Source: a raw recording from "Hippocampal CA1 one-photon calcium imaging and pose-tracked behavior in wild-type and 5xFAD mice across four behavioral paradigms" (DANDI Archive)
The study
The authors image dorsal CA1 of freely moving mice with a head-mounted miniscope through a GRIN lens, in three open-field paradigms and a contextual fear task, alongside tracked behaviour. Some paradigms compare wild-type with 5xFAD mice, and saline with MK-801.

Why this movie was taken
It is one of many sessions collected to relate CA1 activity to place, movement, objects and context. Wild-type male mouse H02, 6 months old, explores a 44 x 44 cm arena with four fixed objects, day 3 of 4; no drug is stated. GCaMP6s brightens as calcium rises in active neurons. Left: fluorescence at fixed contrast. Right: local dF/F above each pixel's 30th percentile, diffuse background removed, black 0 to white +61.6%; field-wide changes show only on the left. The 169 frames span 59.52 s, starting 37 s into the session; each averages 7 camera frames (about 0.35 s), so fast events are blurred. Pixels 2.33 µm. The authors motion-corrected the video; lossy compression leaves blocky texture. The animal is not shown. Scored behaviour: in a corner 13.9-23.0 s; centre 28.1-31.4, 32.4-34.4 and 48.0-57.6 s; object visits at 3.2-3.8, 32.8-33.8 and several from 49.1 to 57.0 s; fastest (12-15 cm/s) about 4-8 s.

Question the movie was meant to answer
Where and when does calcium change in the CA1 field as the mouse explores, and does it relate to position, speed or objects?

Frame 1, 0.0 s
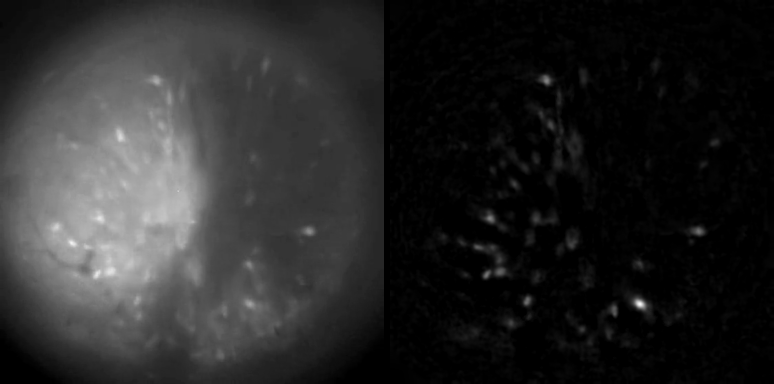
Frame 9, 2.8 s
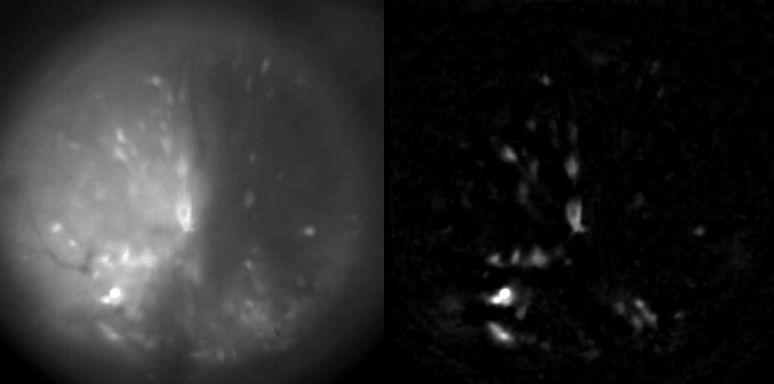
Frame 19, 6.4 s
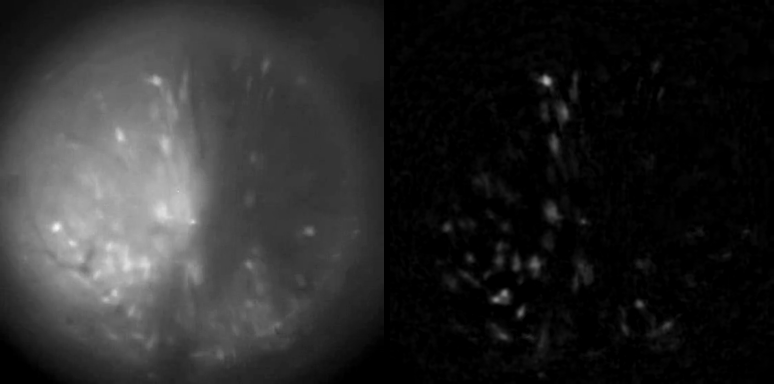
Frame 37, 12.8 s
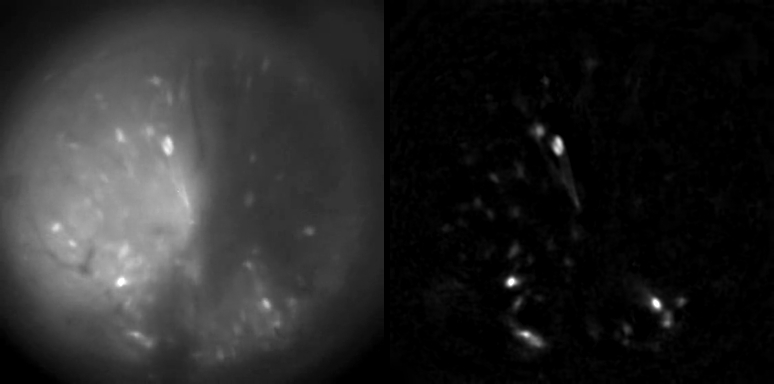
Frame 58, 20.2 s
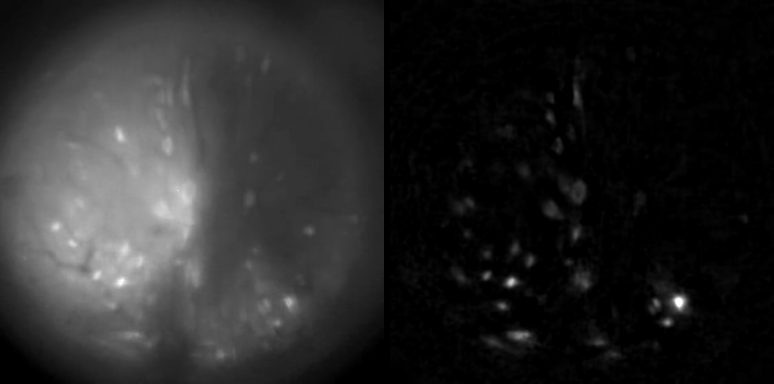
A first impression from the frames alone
Field-wide glow follows running speed while the strongest single-cell bursts come at low speed. The notes report that diffuse fluorescence rises and falls with speed (rank correlation 0.73 over 2 s means, same sign in five other sessions). The strongest local bursts, at 11.7-15 s and 42.9 s, do not need high glow. This suggests two partly independent signals: a broad speed-related one, and sparse bursts that stand out when it is low. It is known that CA1 interneurons and some pyramidal cells are speed-modulated, so the glow could be summed neuropil. Bright and dim tissue change by nearly the same fraction, so blood volume or illumination remains a real alternative.

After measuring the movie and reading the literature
CA1 background glow brightens with running, as expected
In six one-minute clips from four exploring mice, the diffuse glow of the hippocampal imaging field was brighter when the animal moved faster, perhaps because of blurred calcium activity though this was not tested, and the claim that the brightest cells fire mainly when the mouse is slow did not hold up.

The tests that would name the cause (a calcium-insensitive channel, full sessions, camera-rate speed) could not be run. What is seen is a correlation; calcium, blood or light as its source is inference.

The diffuse light does follow movement. In 6 of 6 clips from four mice it correlates positively with speed (0.44-0.84, mean 0.67), beyond all 29 circular shifts in 5 of 6; H32 is marginal. It survives removing active-cell pixels and slow drift. The main clip is less tidy than its 0.73 suggests: dropping the slow, dim 10-26 s, which overlaps a corner stay, leaves 0.39, the second-brightest bin falls at 3 cm/s, and the fastest bout raises glow only from 0.983 to 1.016 of the mean.

The second half of the claim fails. Ranked without clipping, 4 of 10 main-clip transients begin below median speed, and no low-speed excess appears in 0 of 6 clips, that is, none. Two of the five largest main-clip events do lie in the dim stretch (11.3 and 17.0 s), so the reader saw something real but not a rule. The 42.9 s cell, the other example, stays bright as the field reaches its peak glow at 44.6 s. Independence is unresolved: ring-normalised cell activity rises with glow in 4 of 6 clips and falls in 2.

What is the glow? Lateral shift is sub-pixel and its size unrelated to speed. A common gain leaves a spatial residual that repeats between halves of all six clips, and the map recurs across days in H03 (0.87) but not convincingly in H02 (0.38). In 3 of 6 clips a 1-3 s decay on speed fits better, as GCaMP6s would. Against this, bright and dim tissue of the main clip change equally, fine contrast and a vessel shadow scale with glow, and sharpness falls with glow in H32 and H03 day 3, so focus is not excluded there. Blood cannot be dismissed by sign: GFP alone brightens at running onset in cortex, and rat CA1 blood volume tracks speed. Swings here, 5-26%, are larger than that 1%, in different tissue.

I favour summed, blurred calcium at about 55%, with a haemodynamic share unmeasured. Biologically it is unsurprising: CA1 calcium event rate rises from rest to running in PMC10641898, the nearest paper opened, and CA1 units carry speed. The record read does not discuss the background, and the dataset paper was not found. What remains is a graded background-speed relation in free exploration, useful chiefly as a caution for background subtraction.

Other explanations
1. Haemodynamic absorption/oxygenation: about 22%. For: multiplicative-looking change in main; GFP alone brightens at run onset in cortex; rat CA1 blood volume follows speed by about 1.6 s (PMC7713412), and H32 peaks at 2 s, H03 at 1 s. Against: more CA1 blood should dim the light; H02 and H01 peak at 0-0.5 s; large swings. A partial share is likely and unmeasured.
2. LED, gain, cable or tilt light artefact: about 10%. For: equal bright/dim fractions and slope near 1 in main; first background component 66-95% of variance. Against: spatial residuals repeat; H03 dim tissue changes more than bright (0.083 v 0.058), which gain with a positive offset cannot give. Black level unknown, so the dark-rim test is inconclusive.
3. Axial focus change: about 8%. For: normalised sharpness falls with glow in H32 (-0.83) and H03 day 3 (-0.71), and signed vertical shift follows glow in three clips (-0.60, 0.43, 0.43), all at sub-pixel size. Against: main sharpness v speed only -0.22, shift size unrelated to speed. Not excluded in H32 and H03 day 3.
4. Place, arousal or session phase rather than speed: compatible with 1-3 and with the favoured view; the corner stay (13.9-23.0 s) lies inside the dim stretch.
5. Bursts preferring low speed, unmasked by low glow: under 5%; 0 of 6 clips.

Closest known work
Nearest: PMC10641898 (opened). One-photon GCaMP6f in mouse CA1; event rate rises from 1.71 to 2.79 events/min from rest to run, 25.7% of WT cells movement-modulated. Same: CA1 calcium rises with locomotion. Differs: head-fixed, per cell, background subtracted, rest/run. Left as new: only the graded relation of undivided background to speed in freely moving mice, without a shown cause.
PMC6989659 (opened): rat units carry speed in CA1. Same: speed coding. Differs: single-unit electrophysiology.
PMC12119086 (opened): GFP brightens about 1% at run onset in cortex. Main caution. Differs: cortex, head-fixed.
PMC7713412 (opened): rat CA1 blood volume follows speed by 1.6 s. Differs: ultrasound.
PMC8775446 (opened): CA1 miniscope in exploring mice; no glow-speed analysis in passages read.
PMC9908073 (opened): contour-free CA1 decoding, background removed.
PMC12219470 (opened): static dTomato with CA1 GCaMP, a suitable control; glow not analysed in passages read.
PMC12405281 (opened): CA1 one-photon in 5xFAD fear conditioning; not this question.
PMC8432898 (abstract only): speed-modulated CA1, CA3 and septal cells.

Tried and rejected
Static-contrast gain test: slope CI includes 1 in 3 of 6 clips (main, H02 day 1, H03 day 2), below 1 in H03 day 3 (0.84), above 1 in H01 (1.42), includes 0 in H32 (0.01); its imposed-gain control ranged 0.70-1.61, so it is not decisive. Dark-rim test: black level unknown and clipped, inconclusive. Rise/decay skew -0.16 to 0.41, uninformative. Right-panel mean activity (rho 0.85 with glow in main) is contaminated if glow is multiplicative; ring-normalised traces fell to 0.36. First script failed on an import.
Could processing have made it? Averaging 7-10 camera frames and 2 s speed bins blur timing, so lags under about 1 s are weak, but cannot create a relation in 6 of 6 clips. The left panel has one fixed contrast, so no per-frame scaling. Background subtraction and clipping affect only the right panel and could distort the burst ranking, hence the unclipped repeat. One-minute excerpts could exaggerate it: slow state changes are few per clip, and the main clip depends on one such stretch. Lossy compression is unlikely to matter for field means (inference).

